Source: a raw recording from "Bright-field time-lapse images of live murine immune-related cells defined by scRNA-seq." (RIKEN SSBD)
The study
The depositors filmed single live mouse cells, then isolated them with an automated cell picker and profiled them by single-cell RNA sequencing, which gave each cell its type. One set covers three cell lines (T cell, leukemia, hematopoietic progenitor); another covers primary blood CD4+ T, CD8+ T and B cells.

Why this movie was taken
It is one of many recordings pairing a cell's appearance with its sequenced type. This cell was assigned to the leukemia line; the three lines appear to have been imaged as a mixture (inferred from the file name). Greyscale bright field, one focal plane, 20x objective, no fluorescent marker; brightness is optical contrast and depends on focus. 30 frames, 1 min apart, 0 to 29 min. The field is a 32 x 32 µm crop, enlarged 4x from 100 x 100 px (0.08 µm per pixel as shown), with fixed contrast. The crop appears re-centred on the cell in each frame, so travel across the dish cannot be read. Any other cell in view is of unknown type. No treatment or stimulus is recorded; medium, temperature and substrate are unknown. The movie was not selected for any event.

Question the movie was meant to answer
What do the outline, surface and internal texture of this cell look like over 29 min, and do they change?

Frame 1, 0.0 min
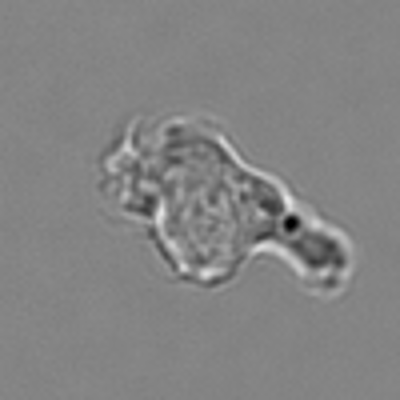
This is a single living mouse leukemia cell, a type assigned afterwards by sequencing. In related white blood cells, shape comes mainly from the cortex, a thin actin-myosin layer under the membrane: branching actin pushes out thin folds at the front, while Rho signalling and myosin contraction shape and retract the rear, often a stalk called a uropod (PMC2808253). With no label or recorded stimulus, the recording asks how much of this shape and texture the cell keeps or remodels by itself over 29 minutes.

At the start the cell is strongly polarized, stretched to about 22 µm instead of rounded. One end carries an irregular cluster of folds and small projections, probably actin-driven ruffles. The opposite end narrows into a blunt, club-shaped extension about 4 µm wide, which resembles a uropod. A single frame cannot show which end leads, and the extension could instead be a broad protrusion or an attached small cell or fragment, although the outline runs smoothly into it.

The broad middle has a fine mottled texture and probably holds the nucleus, whose boundary is not clear. A compact, high-contrast body sits at the neck, perhaps a lipid droplet or dense vesicle. The smooth, continuous flanks give no sign of generalized blebbing or collapse, so the cell looks intact.

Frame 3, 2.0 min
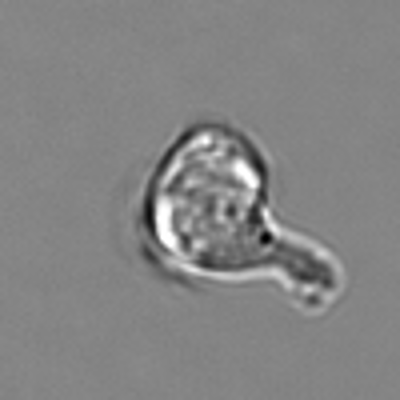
The cell remodels its body within two minutes but keeps the narrow extension, so the two regions are probably under different cortical control. At 1 min the folded end gathers into a compact, high-contrast ridge beside a blurred lobe. A smooth bulge about 3.5 µm wide also swells from the flank beside the neck. Its rounded, nearly granule-free interior suggests a bleb: contraction raises internal pressure, and cytosol pushes the membrane out where the cortex is weak or detached (PMC3989058).

By 2 min the bulge is gone and the body has become a smooth dome about 10 by 12 µm. The cell probably pulled in the bleb as actin and myosin reassembled beneath it. The folds are not wholly withdrawn, since a faint, blurred fringe still lies 2 to 3 µm beyond the dome on the side that bore them; part of the folded membrane has probably lifted off the focal plane. The stronger rim contrast fits a taller body, but a focus shift could contribute.

The extension stays about 4 µm wide with the dense body at its base, consistent with a stable, uropod-like stalk. Its behaviour favours that over a quickly turning-over protrusion, but does not exclude an attached fragment.

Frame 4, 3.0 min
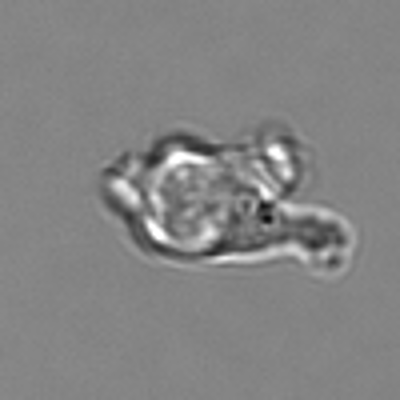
The cell breaks its smooth dome into new protrusions within a minute, so the rounded state was a brief phase of ongoing cortical remodelling. One rounded lobe, about 3.5 by 5 µm, now bulges beside the neck, and another caps the end opposite the stalk. Local actin assembly could push these out as folds, or contraction could drive fluid into blebs where the cortex is weak. The neck-side lobe has parallel ridges at its base, perhaps folded membrane or a cortex left behind by a bleb, but diffraction can also create such lines.

The body lengthens along the stalk's axis, and a rounded region about 6 to 8 µm across becomes clearer at its far end. This is probably the nucleus, although cell curvature could also create its edge.

The stalk swings relative to the body but stays about 4 µm wide, with dense material still at its base. It moves as a continuous part of the cell, which further favours a uropod-like stalk over an attached fragment.

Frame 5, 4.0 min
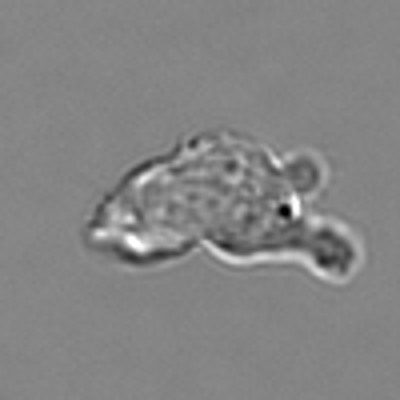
The cell flattens and stretches out from its rounded form, while its far end pushes into a tapered, folded lobe. The bright arcs that outlined the 3 min dome are mostly gone, and fine granules show across the body. This weakens my earlier reading of the rounded region as the nucleus: its edge may have come largely from the dome's curvature.

A sharp notch now indents one flank between the far lobe and the body. It could be a local contractile band or simply a cleft beside the new protrusion. The rim contrast reverses across it, so the two parts probably sit at different heights.

Beside the neck is a smooth, nearly granule-free sphere about 3 µm wide, typical of a bleb. It may be the earlier lobe rounded up, or a new bleb.

The stalk's free part shortens by only about 1 µm, to roughly 4.5 µm, and keeps its width. The dense body stays near the neck, still about 7 µm from the tip, so the body margin has probably crept forward over the stalk's base while the stalk itself stayed about as long.

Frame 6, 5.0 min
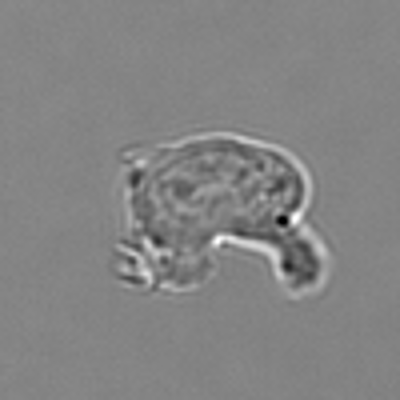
The cell shortens and bends, drawing in its tapered far end while pushing a new lobe out to one side. Its overall span falls from about 23 to 19 µm. The far end is now blunt, with a thin-looking rounded lobe about 4 µm across and a cluster of finger-like ridges at its corner. These ridges could be actin-rich folds or membrane crumpled by retraction. Fine granules reach into the lobe, which suits a flattened protrusion better than a fresh bleb.

The notch has widened into a bay between the lobe and stalk, which favours a cleft beside a protrusion over a tightening contractile band. The flank from there to the stalk shortens from about 8 to 5.5 µm, perhaps because stronger contraction on that side bends the cell.

The spherical bleb is gone, leaving a smooth flank, consistent with cortex rebuilding and retraction within a minute. The stalk swings toward the bay but keeps its width and the dense body at its neck. Curved internal contours reappear, but still do not define the nucleus.

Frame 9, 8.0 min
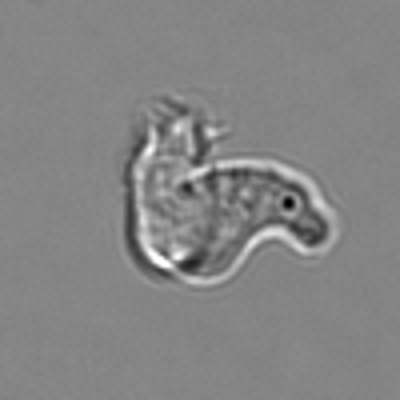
The cell reorganizes its front twice in three minutes while its stalk persists, which strengthens the reading of that stalk as the rear. At 6 min the finger-like ridges give way to a faint sheet reaching about 5 µm beyond the body, probably a thin, actin-driven lamella. By 7 min it has become a blurred, high-contrast fold, as expected if it lifts off the focal plane or crumples during retraction.

By 8 min the end that bore the sheet has a smooth rim, and a ridged protrusion about 5 µm long rises from one side of it. The cell has probably redirected actin assembly by roughly a right angle; swinging of the old fold is also possible.

Granular cytoplasm, and perhaps the nucleus, fills a rounded lobe beside the bay at 7 min. The stalk then swings outward and merges into a tapering rear, carrying the dense body inside the taper. This smoother bay suggests the earlier bend was a temporary contraction. Without travel information, direction of migration remains unproven.

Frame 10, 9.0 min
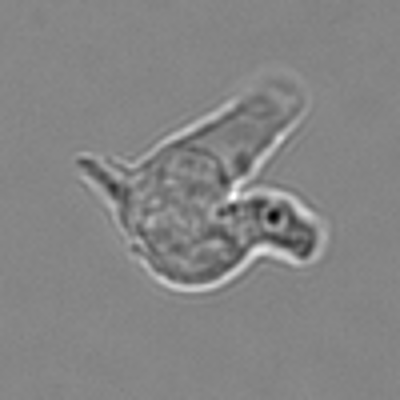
The cell drives out a large new protrusion within a minute, so its front keeps reorganizing while its stalk persists. The short, ridged projection of 8 min is replaced by a smooth-sided lobe about 10 µm long and 4 to 5 µm wide, probably the same protrusion extended and reoriented. Its weak texture and faint tip fit a thin, actin-driven pseudopod that largely excludes organelles, although pressure-driven flow could contribute.

The granular body behind it has rounded to about 9 to 10 µm across. A curved boundary now lies well inside the outline at the lobe's base, so it is not simply the cell's edge. It could be the nucleus held back from the thin lobe, or cortex left behind by a bleb.

A spike about 4 µm long juts from the previously smooth side, perhaps a retraction fibre or a folded remnant of membrane. The stalk stands out again as the taper contracts, keeping its dense body. Its axis lies only about 60° from the new lobe, so the cell is not simply aligned front to rear.

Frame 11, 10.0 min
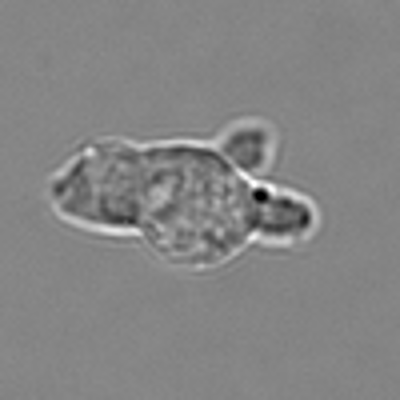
The cell withdraws most of its large lobe within a minute and builds a new broad one opposite the stalk, bringing front and stalk back into rough alignment. The 10 µm lobe is reduced to a blurred, rounded stub about 3 to 4 µm across, probably lifted above the focal plane as it retracts. The inner boundary at its base now appears to continue as the body's outer edge, which favours a cortical or body margin over the nucleus, though the nucleus could lie against it.

The new lobe, about 7 µm long and wide, occupies the side that bore the spike. An oblique dark ridge at its tip may be that spike folded into the advancing membrane, making a trailing retraction fibre less likely. Granules reach into the lobe, so cytoplasm probably flowed in as the other lobe emptied. Competition for actin or membrane could link the two events.

The dense body stays about 4.5 µm from the stalk's tip, as if held there while the neck narrows beside it.

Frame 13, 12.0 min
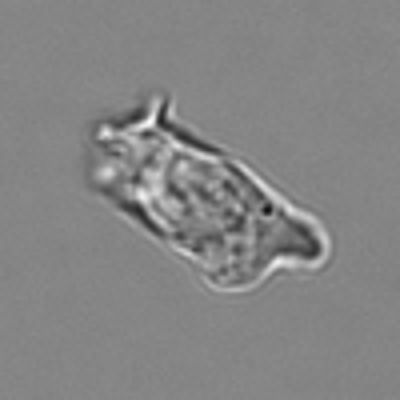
The cell contracts into a compact form, then stretches out again within two minutes, as if contraction and renewed protrusion alternate. At 11 min both lobes have been drawn in and the span falls from about 22 to 17 µm, leaving a body wider across the stalk's axis and a fringe of fine projections at one corner. The projected area drops by about a sixth at the same time and then recovers. Losing both lobes together argues against a simple trade of material between them and suggests broad actomyosin contraction.

By 12 min the cell is about 22 µm long, and the end opposite the stalk bears ridges, bright tips and a spike about 2 µm long. Actin-driven ruffles probably spread from the fringe, though contraction could also wrinkle slack membrane. Rim contrast reverses along the flanks, so this end probably lies at a different height from the rear.

The stalk's base broadens into a smooth, granule-poor taper. The dense body now sits inside it, about 5.5 µm from the tip rather than 4.5, so it is not rigidly held there.

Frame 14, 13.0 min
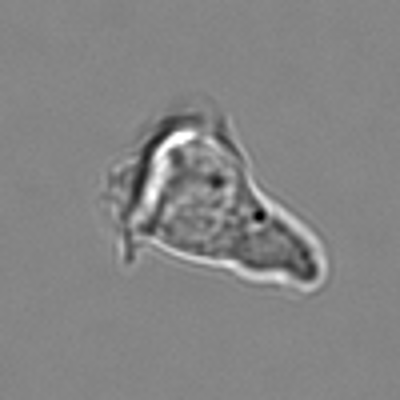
The cell draws its body into a wedge within a minute, widening opposite the stalk while its rear lengthens into one continuous taper. The end that carried ruffles and bright tips is now about 11 µm across, bounded by a thick, high-contrast ridge. Contraction probably pulled the ruffles back into a steep body margin or upright fold, though focus exaggerates the edge. A faint, crumpled fringe still reaches about 2 µm beyond it, with a thin spike at one corner, so some membrane remains extended. It could be new actin-driven ruffling or a remnant left by retraction.

The granular bulge beside the stalk's base flattens away, and granular cytoplasm probably shifts toward the widened end. The dense body now lies about 7 µm from the stalk tip, up from 5.5, either because the rear stretches past it or because it moves forward. A second, softer dark spot appears deeper in the body, perhaps another vesicle or droplet coming into focus. The nucleus remains undefined.

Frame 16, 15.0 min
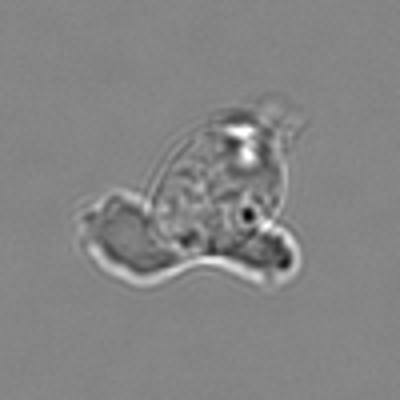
The cell splits its wedge into three lobes within a minute, then gathers its granular contents into the middle, so its internal material shifts along with its outline. At 14 min the thick ridge is gone and only a trace of fringe remains, at the tip of a broad lobe opposite the stalk. A granular dome about 8 µm across rises between that lobe and the stalk, and the flank facing away from the dome bends into a bay. The dome's texture makes it unlikely to be a fresh bleb; contraction probably squeezed cytoplasm, and perhaps the nucleus, into it.

By 15 min the dome has become an oval body about 10 by 12 µm, while the opposite lobe has shrunk to about 6 µm and lost most of its granules. Its contents probably flowed into the body, leaving a thinner, actin-rich lobe. Ridges and a faint flap at the oval's far end suggest new ruffling or crumpled membrane.

The stalk shortens as the bay opens out. The dense body now lies in the granular body, about 5.5 µm from the tip instead of 7, consistent with the body taking in the stalk's base.

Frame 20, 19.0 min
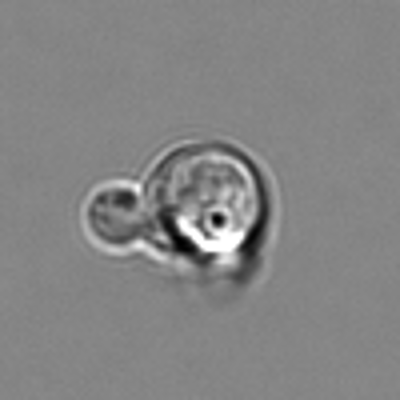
The cell rounds up again, and for the first time its stalk is no longer recognizable, so the presumed rear is also open to remodelling. At 16 min the oval's far end drives out a blunt lobe about 7 µm wide, probably by actin assembly. By 17 min this lobe is gone, and the opposite lobe has stretched into a tapered sheet with a faint fringe.

The body then contracts into a smooth dome about 10 µm across, while the sheet draws back into a sphere, about 6 µm across at 18 min and 5 µm at 19 min, joined by a pinched neck. Its origin and the dark spots inside it suggest a retracted, rounded protrusion rather than a fresh bleb.

The stalk is still about 4 µm wide at 17 min, becomes a folded ridge at 18 min, and leaves only blurred material beside a high-contrast crescent at 19 min. It has been absorbed or has tipped out of focus beneath the body. The dense body is inside the dome, but it already lay in the body at 15 min, so it cannot decide between these. The sphere grew from the sheet on the opposite side, so it is not the old stalk. My reading of a stable uropod is therefore weaker.

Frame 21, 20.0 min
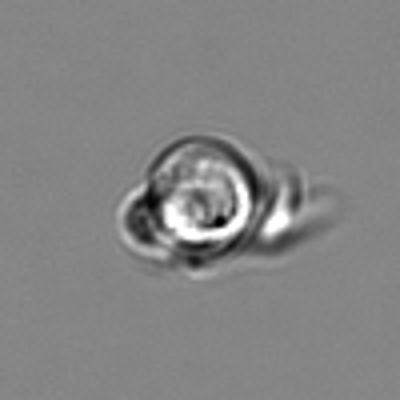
The cell pulls its knob back toward the body while extending material on the opposite side, so it begins to repolarize while its body is still rounded. The pinched neck of 19 min is gone, and the 5 µm sphere has become a broad cap projecting only about 2 to 3 µm from the dome. This supports a retracting protrusion whose cortex and cytoplasm are rejoining the body, although part of it may be tucked beneath the dome. The dome stays about 9 to 10 µm across, and its stronger, longer inner crescent fits a steeper, still contracted body, though a focus shift could contribute.

Opposite the cap, a folded extension now reaches about 7 µm, with a high-contrast ridge near its base and a faint tip. It could be a new actin-driven sheet or the old stalk swung round. A small dark tag, about 1 µm long, also projects from the dome near where the blurred stalk material lay at 19 min, so it could be what remains of the stalk. The dense body remains inside the dome rather than in either structure, so it cannot settle which.

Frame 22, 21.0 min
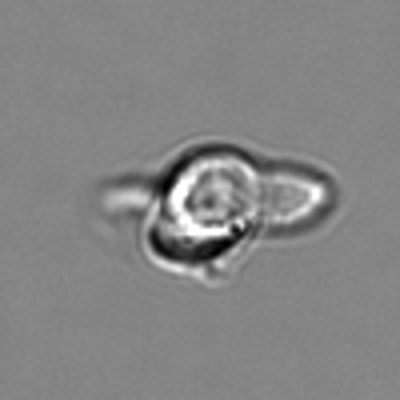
The cell breaks its rounded symmetry and fills the folded extension into a smooth, blunt lobe about 6 µm long and 5 to 6 µm wide. The dome narrows from about 9 to 8 µm meanwhile, so cortical contraction probably drove cytoplasm into the lobe, with actin perhaps helping to shape it. Its continuous rim matches the dome's, suggesting a thick lobe at a similar height rather than the thin sheet I considered at 20 min.

The former knob no longer projects as a separate cap; a broad crescent, about 8 µm wide, now underlies the dome. It may be the same membrane and cortex spreading as they rejoin the body, and its reversed contrast suggests a different height. A small tag beside it persists.

Opposite the lobe, a blurred projection about 4 µm long appears, either a new protrusion or the old stalk swinging back. The dense body now sits at the dome's edge near the lobe's base, resembling its earlier place at the neck, but this lobe is wider than the stalk, so its identity stays open.

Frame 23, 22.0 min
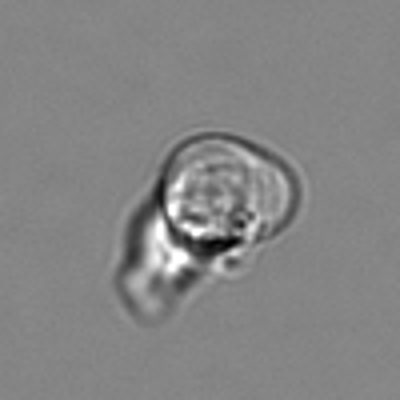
The cell pulls its blunt lobe back into the body while extending material on a different side, so it redistributes its contents without settling on one axis. The lobe shortens from about 6 to 3 to 4 µm and broadens until its rim runs smoothly into the dome's, giving a body about 11 by 9 µm. Cytoplasm probably flowed back as the lobe's cortex contracted. The dome's thinner rim and clearer granules suggest some flattening, though focus could contribute.

A blurred extension about 7 µm long and 5 µm wide now projects obliquely opposite the lobe. The 4 µm projection has probably swung round and joined membrane from the shrinking crescent; new actin-driven growth could also add to it. Its blur suggests a different height from the body.

The tag rounds into a small knob, perhaps a bleb or retracted membrane. The dense body stays at the lobe's base, but the lobe's ready shortening and broadening make it less likely to be the old stalk.

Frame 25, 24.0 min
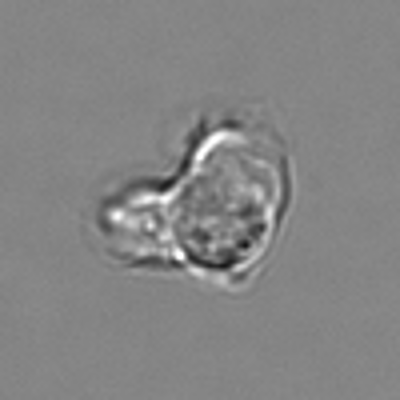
The cell draws in and re-extends its protrusions within two minutes, so it still changes axis repeatedly. By 23 min the 7 µm extension has shortened to a blurred, high-contrast stub projecting about 3 µm, while the blunt lobe sharpens into a thin taper. Contraction probably emptied the extension into the broader body. By 24 min the taper is gone and a lobe about 6 µm long and wide projects near the former stub, probably the stub refilled and swung round, though new growth is possible. Its bright folds suggest organelle entry or crumpled membrane. A faint fringe with a spike about 2 µm long also appears on another side, consistent with actin-driven ruffling.

A curved crescent now bounds the granular body well inside thin outer membrane, so part of it may be the nuclear margin rather than the cell's edge. The dense body lies across the cell from the new lobe, arguing against that lobe being the old stalk. The small knob still sits beside the dense body, so its persistence makes a brief bleb less likely.

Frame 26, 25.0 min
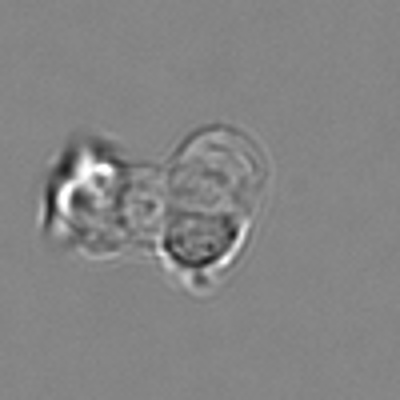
The cell drives its short lobe into a broad protrusion within a minute, so it commits more material to this side than at 24 min. The lobe lengthens from about 6 to 10 µm and flares to about 8 to 9 µm at its tip, with a narrower base about 6 µm wide. Granules fill its middle, so cytoplasm has probably flowed in behind actin-driven growth or under contraction of the body. Its tip carries thick, high-contrast folds, which could be upright ruffles or crumpled membrane above the focal plane.

The fringe and spike are gone, and that part of the body now has a thin, smooth rim, consistent with retraction and flattening. The opposite part keeps a strong dark crescent around a granular compartment about 6 µm wide, with a faint line across its inner side. This could be a nuclear lobe or a steeper, contracted region, so the nuclear margin remains unproven. Dense material stays at its edge, and the small knob persists outside it, perhaps as a rear remnant.

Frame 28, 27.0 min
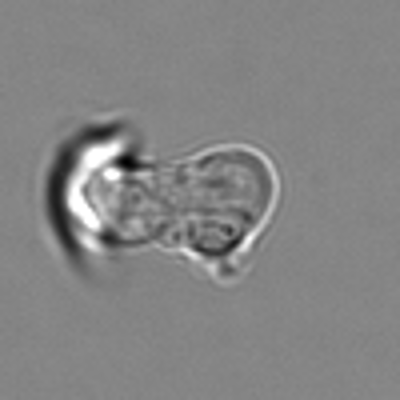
The cell pushes its large protrusion to its greatest length, then begins to shorten it while the tip spreads and rolls up, all on one axis that is steadier than at 22 to 24 min. By 26 min the lobe reaches about 13 µm from the rounded body, ending in a faint, uneven fringe with a bright spot at one corner. By 27 min it has drawn in to about 10 µm, and the tip has broadened from about 9 to 13 µm into a curved, high-contrast ridge. Actin probably pushed out a thin sheet that then curled up or folded back as a ruffle; defocus exaggerates its thickness.

The rounded body narrows from about 11 to 9 µm and lengthens slightly along the lobe's axis, while the neck stays about 7 µm wide. This fits a body pulled into line with the lobe; the granules do not show clearly which way cytoplasm moves. The dark-edged compartment also narrows from about 6 µm at 25 min to 4 µm, which weakens my suggestion of a nuclear lobe and favours a steep, contracted region. The dense body fades among similar spots at 26 min, so it is hard to follow here.

The small knob persists on a tapered tip at the body's edge, away from the ridge. It may be a new rear or tether, but travel direction remains unknown.

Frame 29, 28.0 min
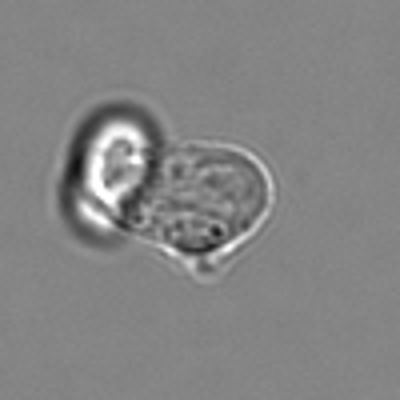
The cell goes on drawing its lobe back toward the body, and its tip curls or rounds up as its cortex probably contracts. The 13 µm open ridge has closed into a blurred, high-contrast oval about 8 by 12 µm at its outer halo, which probably overstates its true size. This fits a lobe raised above the focal plane, though a cup-shaped ruffle closing on itself could look similar. A separate bright band along one side suggests that some folded membrane remains.

The narrower, granule-filled stretch behind the ridge has merged into the body, now a broad oval about 9 by 11 µm. Granular cytoplasm has therefore probably flowed back from the lobe, continuing the shortening that began at 27 min.

Away from the lobe, the tapered tip with its small knob persists, as does the dark-edged compartment, still about 4 µm wide. A dark spot is distinct again about 3 µm from the knob, where the dense body lay before it faded, so it is probably the same body. Together these suggest a developing rear or tether, but without travel or adhesion information it stays unproven.

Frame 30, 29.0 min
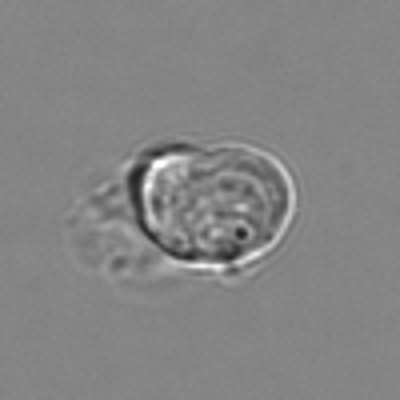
The cell takes most of its raised lobe back into the body and spreads thin membrane from the same side, so it keeps that side active while changing the kind of protrusion. The thick, blurred oval is gone, and the granular body has grown from about 9 by 11 to 10 by 13 µm, as expected if contraction returned the lobe's cytoplasm. Beyond its steep new margin, a faint, wrinkled sheet reaches about 5 µm. It is probably an actin-driven lamella, though the old lobe's membrane could also have unfolded and settled into focus.

The tapered tip flattens into the rim, leaving only a slight knob near the dense body, which weakens my idea of a developing rear. Curved internal contours still do not define the nucleus.

Over 29 minutes, outline and surface change almost every minute, while the granular texture persists. A dense body is present at both ends of the recording and is probably the same one, but it faded among similar spots around 25 to 27 min. The cell stays intact and is probably motile, but migration remains unproven.

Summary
This leukemia cell repeatedly remakes its outline while staying intact. Known white-cell mechanics suggest two linked processes: actin assembly extends folds, sheets and lobes, while actomyosin contraction rounds the body and moves cytoplasm between regions. Neither was labelled here.

From 0 to 17 min the cell kept a stalk about 4 µm wide, resembling a uropod, with a dense body 4.5 to 7 µm from its tip. The rest of the cell rounded by 2 min, sent out lobes and a probable bleb at 3 to 4 min, redirected its protrusions at 8 to 10 min, contracted at 11 min and formed three lobes at 14 min. At 18 to 19 min the stalk folded and was lost from view as the body rounded into a dome. At 20 to 24 min protrusions changed sides repeatedly. One side then dominated: a lobe grew to about 13 µm by 26 min, began to shorten at 27 min and mostly rejoined the body by 29 min, leaving a faint, wrinkled sheet.

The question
The movie answers this clearly for outline and surface, and partly for internal texture. The outline ranges from elongated with a stalk (0 min), through bent (8 min) and three-lobed (15 min), to a rounded body with a blurred extension (22 min) or thin sheet (29 min). The surface alternates between smooth rims and folds, spikes and faint sheets, often within a minute. The interior stays finely granular, but the granules shift and curved contours come and go. One dense body stands out to 20 min; later it competes with similar spots and fades around 25 to 27 min, though one is distinct again by 28 min. Some of that change reflects cell height and focus, and the nucleus is never securely outlined.

Three other recordings assigned to this line were compared. Two cells carry a similar stalk and ruffle elsewhere; the third is mostly rounded, with brief lobes. A stalked, ruffling form is therefore not peculiar to this cell, but not universal either.

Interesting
1. The stalk outlasted many frontal changes, then was lost as the cell rounded. A uropod-like rear may have been dismantled, allowing repolarization, or it may have tipped beneath the body: in another cell of this line the stalk sinks almost out of sight at the body's edge and reappears within two minutes. Another cell trails thin fibres from its stalk tip and spreads thin sheets at the other end, as expected of a rear. Confidence is moderate for the shape change and for uropod identity, low for true dismantling. Test with focal stacks of myosin, ezrin and F-actin with travel recorded, then inhibit ROCK. Microtubules are another candidate, since T cells lose stable uropods when they are depolymerized (PMC2808253).

2. The dense body lay near the stalk base, and later a dark spot, probably the same body, lay about 3 µm from a small knob that lasted from about 20 to 29 min. The knob first appeared near where the stalk vanished, so it may be a remnant of the old rear. The body could be a lipid droplet or an endo-lysosome, which gather at the uropod in polarized T cells (PMC13503823). Confidence is low: proximity may be chance, the body was hard to follow around 25 to 27 min, and a similar body in another cell wanders well away from its stalk. Test with lipid and lysosome dyes, a centrosome marker and focal stacks.

3. The cell's projected area dipped at about 2, 11, 19 to 20 and 23 min, with protrusion between. This might reflect repeated bursts of contractility, but the spacing is uneven (about 9, 9 and 3 min) and out-of-focus sheets are partly missed, so there is no evidence of a rhythm and confidence is low. Test with longer, faster recordings of many cells carrying a RhoA activity sensor.

